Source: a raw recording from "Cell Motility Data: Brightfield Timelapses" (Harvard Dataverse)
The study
Human lung fibroblasts (CCL-151) were embedded in 3D light-crosslinked PEG-peptide hydrogels carrying the RGDS adhesion peptide, with 0 or 10 mM of a self-assembling collagen-mimetic peptide linker (CMP1a), to test how the matrix affects cell motility.

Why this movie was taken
It is one recording of a routine set (three gels per condition, two fields per gel, one session), not chosen for what it shows. This is the 0 mM control, gel 2, field 1. Grey is transmitted light (laser-scanned brightfield, 10x/0.3); there is no fluorescent marker. One fixed focal plane was taken from a z-stack, so cells above or below it are blurred. 25 frames, 30 min apart, 0 to 12 h (about 24 to 36 h after encapsulation), 37 C, 5% CO2; no stimulus is recorded. 1.248 µm per pixel, field 639 µm wide. Drift is uncorrected: an estimated net 60 µm right and 80 µm up, in steps of up to about 25 µm. Motion shared by all objects is gel or stage drift, not migration. Focus can drift, and background brightness can be uneven and change.

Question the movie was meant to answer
Do fibroblasts in the gel without collagen-mimetic peptide change shape or position over 12 h, beyond the shared drift, and how?

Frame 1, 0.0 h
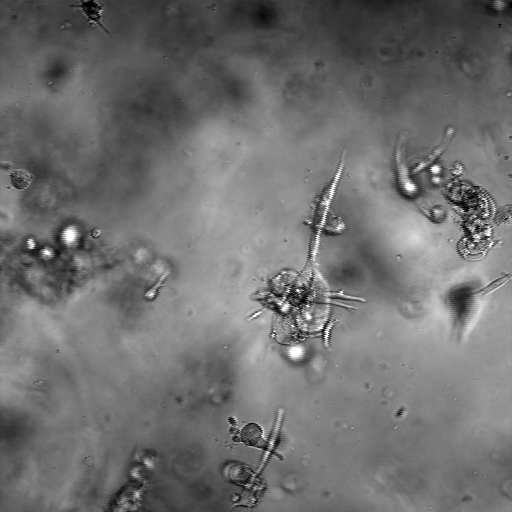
Lung fibroblasts are held here inside a synthetic PEG-peptide mesh, which they can grip only where integrins bind RGDS. In such 3D gels, a fibroblast normally pushes out actin- and microtubule-supported protrusions, anchors them, and pulls with actomyosin. Because the mesh is much finer than a cell, the body usually advances only if proteases cut the network or the cell squeezes through defects; I assume these crosslinks are cleavable. With no collagen-mimetic peptide, this control asks how far adhesion and the bare network alone allow cells to reshape and travel.

About a day after encapsulation, some cells have already spread. A central mass, some 80-100 µm across and so probably several cells clumped together, sends out one tapering process about 150 µm long, plus shorter, straight spikes from its flanks. That implies adhesion and cytoskeletal polarisation have begun, though a still frame cannot show whether the process is growing, holding or retracting. Other cells near the right edge and below the central mass also bear slender, blunt-ended arms, while several remain rounded. The dark, granular, lobed clump at the right could be stressed or dying cells, or simply a dense aggregate; without a viability marker, that stays open.

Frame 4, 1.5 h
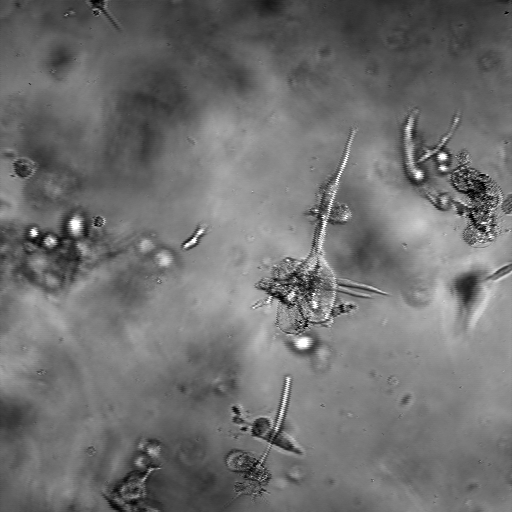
After subtracting the drift shared by the bodies and out-of-focus cells (roughly 9 µm sideways, 13 µm up), fibroblasts are still elongating while most bodies hold their place. The lower cell's straight process gains about 30 µm, the central mass's flank spikes about 20 µm, and its long process about 15 µm, so that process is growing rather than holding. These 10-20 µm/h rates fit actin-driven tips supported by microtubules and gripping RGDS, with bodies perhaps held back by mesh too fine for the nucleus.

Beside the lower process, a rounded cell's thin arm broadens into a tapered wedge as its dark body shrinks, suggesting cytoplasm is moving into the arm. Below the flank spikes, a curved arm disappears while a short new one points outward, so protrusion is not one-way.

One small elongated body left of centre travels steadily along its axis, about 55-60 µm, away from a stationary round neighbour. It is probably a migrating cell, perhaps in a pre-existing channel, but could be the in-focus tip of a process.

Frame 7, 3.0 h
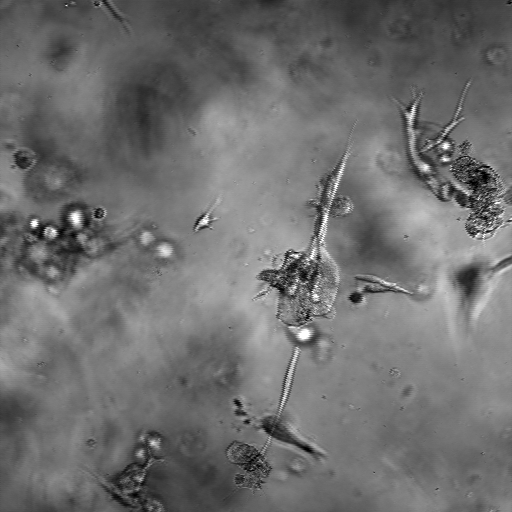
After the shared drift (about 10 µm) is removed, some fibroblasts have moved from extending arms to carrying their bodies along, so the bare RGDS network allows some travel. The two "flank spikes" of the central mass now look like one or two slender cells leaving it: their rear ends separate between 2.0 and 2.5 h while the shared front advances about 30 µm. That corrects my earlier reading of anchored protrusions, though an out-of-focus link could remain. Beside them, the short projection also detaches and rounds up, perhaps a retracting cell or shed fragment.

The wedge-shaped cell's front gains about 30 µm and its rear follows by roughly half that, probably pulled by actomyosin. The lower straight process keeps growing at about 20 µm/h, whereas the long process stalls and its tip thins.

At the upper right, blunt arms fork as they extend, suggesting competing actin-rich tips. The small traveller does not slow gradually: its body moves about 20 µm by 2.0 h, then stops while it keeps a thin front arm and sprouts short spikes, favouring a probing whole cell over a process tip.

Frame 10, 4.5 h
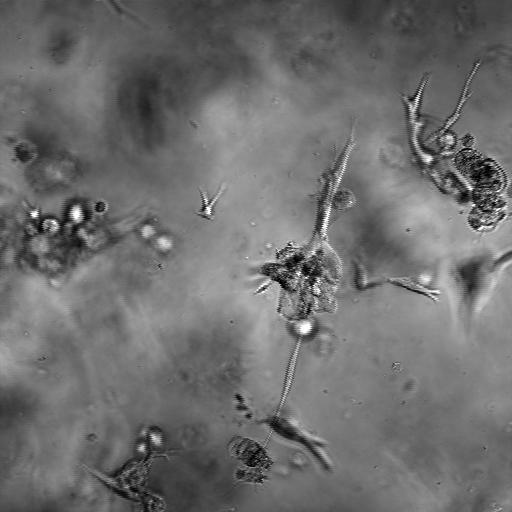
Several fibroblasts are now splitting their leading edges, as though testing more than one route through the mesh. With about 8 µm of shared drift removed, the small traveller's body stays put while it raises a second arm about 35 µm long. The wedge-shaped cell's front also forks and gains roughly 25 µm, outpacing its body. At the upper right, one branch grows about 15 µm as its sibling shortens, which fits rival tips competing for actin and RGDS-bound adhesions.

The slender cell leaving the central mass keeps translocating at about 20 µm/h; its rear keeps pace with its front, which then forks. The rounded body behind it re-extends an arm, and a thin strand joins the two. That argues against my shed-fragment reading: it is probably a living cell, or a trailing part of the slender one.

The lower straight process almost stops as its tip reaches the rounded cell beneath the central mass, perhaps through contact, though blur could hide growth. The long process remains stalled and puts out a side spike.

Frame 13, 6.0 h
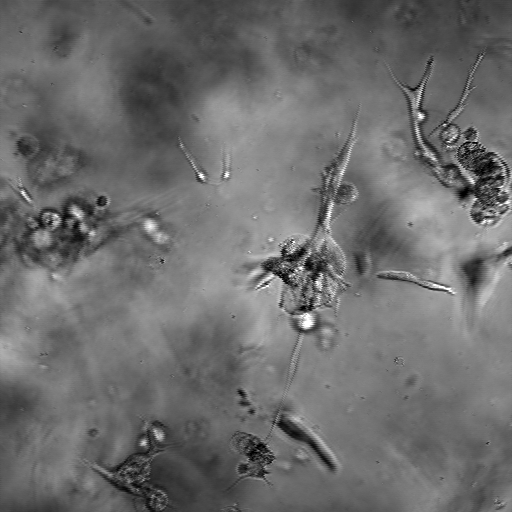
Fibroblasts that had forked now resolve their forks in two ways. In the slender cell and the wedge-shaped cell, one tip disappears and a single front remains (about 8 µm of shared drift removed), as expected when one branch wins adhesion and traction. The wedge's trailing tail also draws in, completing a compact rod. The slender cell's strand to the body behind vanishes by 5.0 h as its rear thickens, suggesting snapping or reabsorption. Its rear then holds while its front gains about 15-20 µm, so it stretches rather than travels.

At the upper right, both branches lengthen, one by about 45 µm and the other by about 15 µm, weakening my strict-competition reading.

The small traveller does not choose: its body empties into diverging arms and its base advances about 35 µm, leaving two segments joined by a faint bridge. One nucleus cannot follow both, so this may be a cell being pulled apart, two cells separating, or the forked front of a cell mostly out of focus.

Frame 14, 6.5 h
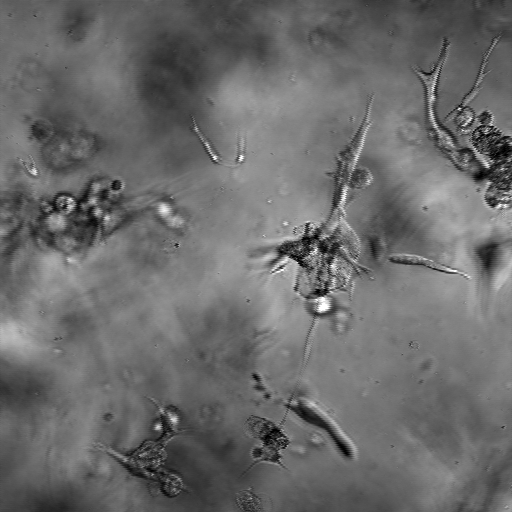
Fibroblasts now mostly hold their bodies in place and rework their fronts, once a large shared shift (about 18 µm right, 20 µm up) is removed. At the upper right, one tip of the fork retracts by about 30 µm while its sibling and the neighbouring branch hold, probably because its adhesions failed and actomyosin drew it back. This restores some support for competition, though with a delay, since both tips had first grown.

The central mass pushes a two-pronged protrusion about 15 µm farther toward the slender cell, perhaps along the track that cell left. The slender cell itself pauses: both ends stay put as its rear half fills and its front thins. The long and lower processes also hold.

The small traveller's bases keep their spacing and faint bridge, making active separation less likely and favouring one connected structure. A small spindle at the far left, whose front was already forked, spreads its two prongs and draws its rear forward about 20 µm, though focus could affect its apparent length.

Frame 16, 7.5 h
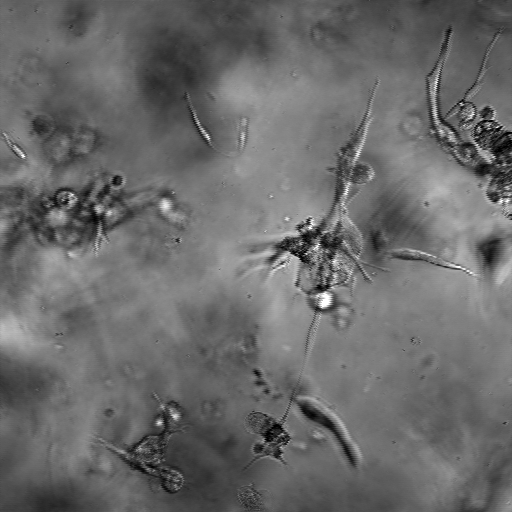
Fibroblasts swing back towards travel, resolving forks into single fronts once the roughly 6 µm shared shift is removed. The small far-left spindle loses its fork and moves steadily along its axis, front by about 35 µm and rear by 20 µm. At the upper right, the losing prong stays until 7.0 h, then shrinks to a stub as its sibling gains about 10 µm, consistent with actin and tension shifting to the winning tip.

The rod-shaped cell beside the lower process pushes its front about 20 µm by 7.0 h, then pauses, while its rear moves little: bursts of extension ahead of body transport. The long process resumes growth, by about 15 µm, so its stall was not permanent.

The central mass's upper prong nears the slender cell's rear; the slender cell adds about 10 µm at its front.

The small traveller's segments diverge, the left moving about 18 µm and stretching the faint bridge. This revives separation, which I had thought less likely, though a connected, forked cell remains possible.

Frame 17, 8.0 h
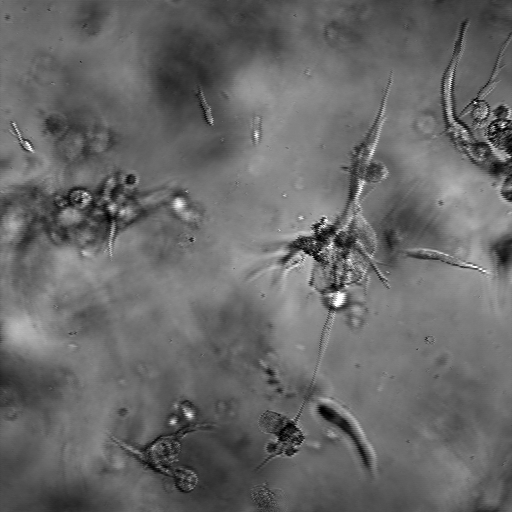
Fibroblasts now cut away losing protrusions and concentrate on single fronts, once the roughly 18 µm rightward shared shift is removed. The clearest case is the small traveller: its faint bridge disappears, the left segment's rear springs forward about 30 µm while its tip gains under 10 µm, and the right segment's rear draws in about 10 µm. A speck stays in the gel near the left segment's old rear, perhaps torn-off adhesion material. Both ends shortening away from the gap suggests that a tensed link snapped and actomyosin recoiled. That strengthens separation over a connected fork, though whether these are two cells or one cell and a fragment is unresolved.

The lower-left cell loses its upward arm as its right arm gains about 15-20 µm, and the left cluster's forked process becomes one tip. The central mass's thin upper prong fades and shortens while its thicker sibling gains about 10 µm, so its approach to the slender cell was not sustained; the slender cell holds.

The rod-shaped cell resumes and now moves as a unit, front and rear each by about 10 µm. The far-left spindle keeps moving but forks again, showing that branching and travel can coincide.

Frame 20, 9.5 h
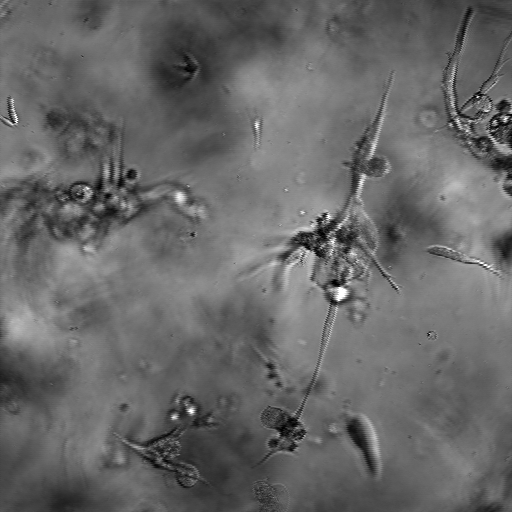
Fibroblasts are now in the catching-up phase: rears release and shorten cells whose fronts had already extended, probably through actomyosin contraction and adhesion turnover. With about 6 µm of upward shared drift removed, the rod-shaped cell's rear comes in by about 40 µm, spread over all three intervals, while its front gains about 10-15 µm. It becomes shorter and stouter, though tilting out of focus could contribute. The slender cell also resumes, rear by about 25 µm and front by 15 µm; the central mass's prong grows a similar distance behind it without closing the gap.

The small traveller's left segment moves off about 50 µm, fastest by 8.5 h, then splays into prongs while its former partner stays. This confirms physical independence but not two nucleated cells: cells without nuclei can migrate on lines and flat surfaces, although 3D migration reportedly needs the nucleus (PMC7500557). The far-left spindle travels about 30 µm as its fork opens into a V.

At the upper right, the losing prong's stub regrows a thin side arm of about 30 µm at 9.0 h and withdraws it by 9.5 h, so a lost branch is not permanently silenced. The left cluster loses its downward process by 8.5 h and shows straight opposite spikes from 9.0 h, suggesting repolarisation or different cells reaching focus.

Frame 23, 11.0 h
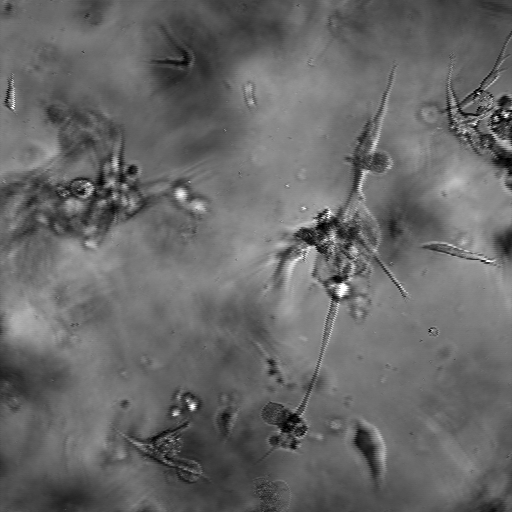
Fibroblasts now show how abruptly an established front can fail. With about 6 µm of shared upward drift removed, the long upper-right process, apparently the earlier winner, shortens by about 70 µm between 9.5 and 10.0 h into a thick, blunt stump. By 10.5 h the stump has drawn back nearly 30 µm more, with a thin thread reaching well beyond it, either a new tip or partly a retraction fibre. The thickening favours true retraction over focus loss: adhesions probably gave way and actomyosin pulled the cytoplasm back, so winning a fork was not permanent.

The lower-left cell's upper arm loses its branched end by 10.0 h. That piece rounds up, moves about 25-30 µm away and re-elongates: either a departing cell or a motile fragment.

Elsewhere, extension resumes. The traveller's left segment slows and pushes two long, diverging prongs, while its former partner withdraws a trailing tail and sets off, by about 35 µm. The rod-shaped cell moves on, front and rear each by roughly 15-20 µm, and the central mass's prong gains about 15 µm. The slender cell stops travelling while its thick rear thins and its front fills. The far-left spindle closes its V by 10.0 h and moves on, front by about 25 µm. The long and lower processes hold.

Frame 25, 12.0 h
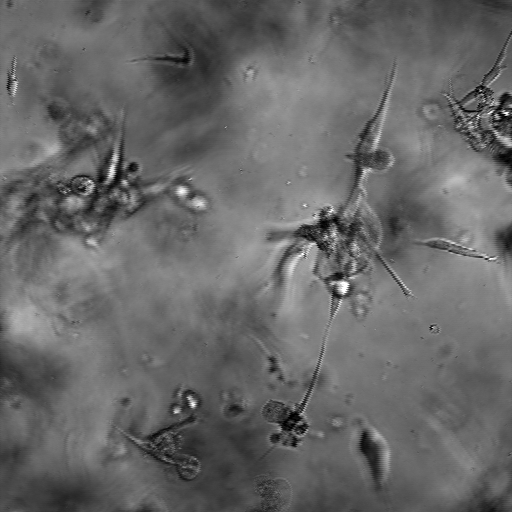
Fibroblasts end the recording still gaining and losing fronts, with most bodies in place (shared upward drift about 3 µm). The small traveller's left segment shows a sequence: its lateral prong gains roughly 20 µm by 11.5 h, and only then does the other prong fade, consistent with the winner drawing off actin and tension, though loss of focus could contribute. Its presumed former partner keeps going, by about 25 µm, looking round at 11.5 h and splayed again at 12.0 h; tilting could shorten its outline.

At the upper right, the collapsed process's thin, tapered tip holds until 11.5 h, then loses about 25-45 µm, leaving thin prongs: probably another adhesion failure. The slender cell holds its front while its rear re-extends about 12 µm toward the central mass, suggesting weakened polarity. The far-left spindle advances about 20 µm, rear lagging. The lower process still spans its gap but thins along its middle by 12.0 h, so its cytoplasm is being redistributed or part of it leaves focus. New spikes from the central mass and left cluster may partly be entering focus.

Over 12 h, this bare RGDS gel permitted continual reshaping, but sustained travel in only a few slender cells or fragments.

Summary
Fibroblasts in this RGDS gel repeatedly extended processes and kept or lost them, while most bodies stayed put. Actin, microtubules, integrins and actomyosin probably drive this cycle, with the fine mesh limiting body passage; none was imaged. From 0 to 4.5 h growth dominated: the lower process lengthened about 60 µm, and a slender cell left the central mass, its front advancing nearly 90 µm. From 4.5 to 8 h cells forked and mostly reduced to single fronts, and at 8.0 h the small traveller's link broke and both ends recoiled. By 9.5 h rears had caught up, notably in the rod-shaped cell. From 9.5 to 12 h the forked cell beside the dark clump lost its main process, although that front had seemed established. I suggested the central mass's prong followed the slender cell's track; by 12 h it points well away from that cell, which weakens the idea. Travel and branching were asynchronous, so I infer local control.

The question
Yes, fibroblasts changed both shape and position beyond the shared drift, but unequally. Reshaping is answered clearly: 0.0 against 4.5 h shows extension, 4.5 to 6.5 h forking and fork loss, and 9.5 against 12.0 h collapse. Displacement is answered partly. After drift subtraction, the slender cell's front advanced about 110 µm, the rod-shaped cell's body about 80 µm after 4.5 h, and the small traveller's left segment about 200 µm, whereas the clusters and central mass stayed put. One focal plane hides vertical movement, some identities are uncertain, and drift limits precision. The movie alone cannot show what collagen-mimetic peptide changes.

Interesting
1. The smallest objects, the traveller and its segments and the far-left spindle, travelled farthest, averaging roughly 15-20 µm/h, in runs and halts: the traveller's body stood still from about 2.0 to 3.5 h. They may be anucleate fragments freed from the limit a nucleus sets in fine mesh. Confidence is low: small or partly focused cells would look similar, and 3D migration reportedly requires the nucleus (PMC7500557), which favours small nucleated cells. Test with live nuclear and membrane dyes in full z-stacks.

2. The lower process reached the rounded cell beneath the central mass by about 4.5 h and still spanned the gap at 12 h, though thinned, while the upper-right process collapsed. Contact may stabilise it, but the central mass's long process also lasted 12 h without visible contact, so contact is not needed for persistence. Persistence is fairly certain, contact is not. Test with confocal membrane and N-cadherin imaging, then cut the process by laser.

3. An established process shortened about 70 µm between 9.5 and 10.0 h and nearly 30 µm more by 10.5 h, and the traveller's link recoiled at 8.0 h. Stored tension released by adhesion failure could explain both; confidence is moderate. Test with blebbistatin, paxillin imaging and bead-based traction measurements at minute intervals.

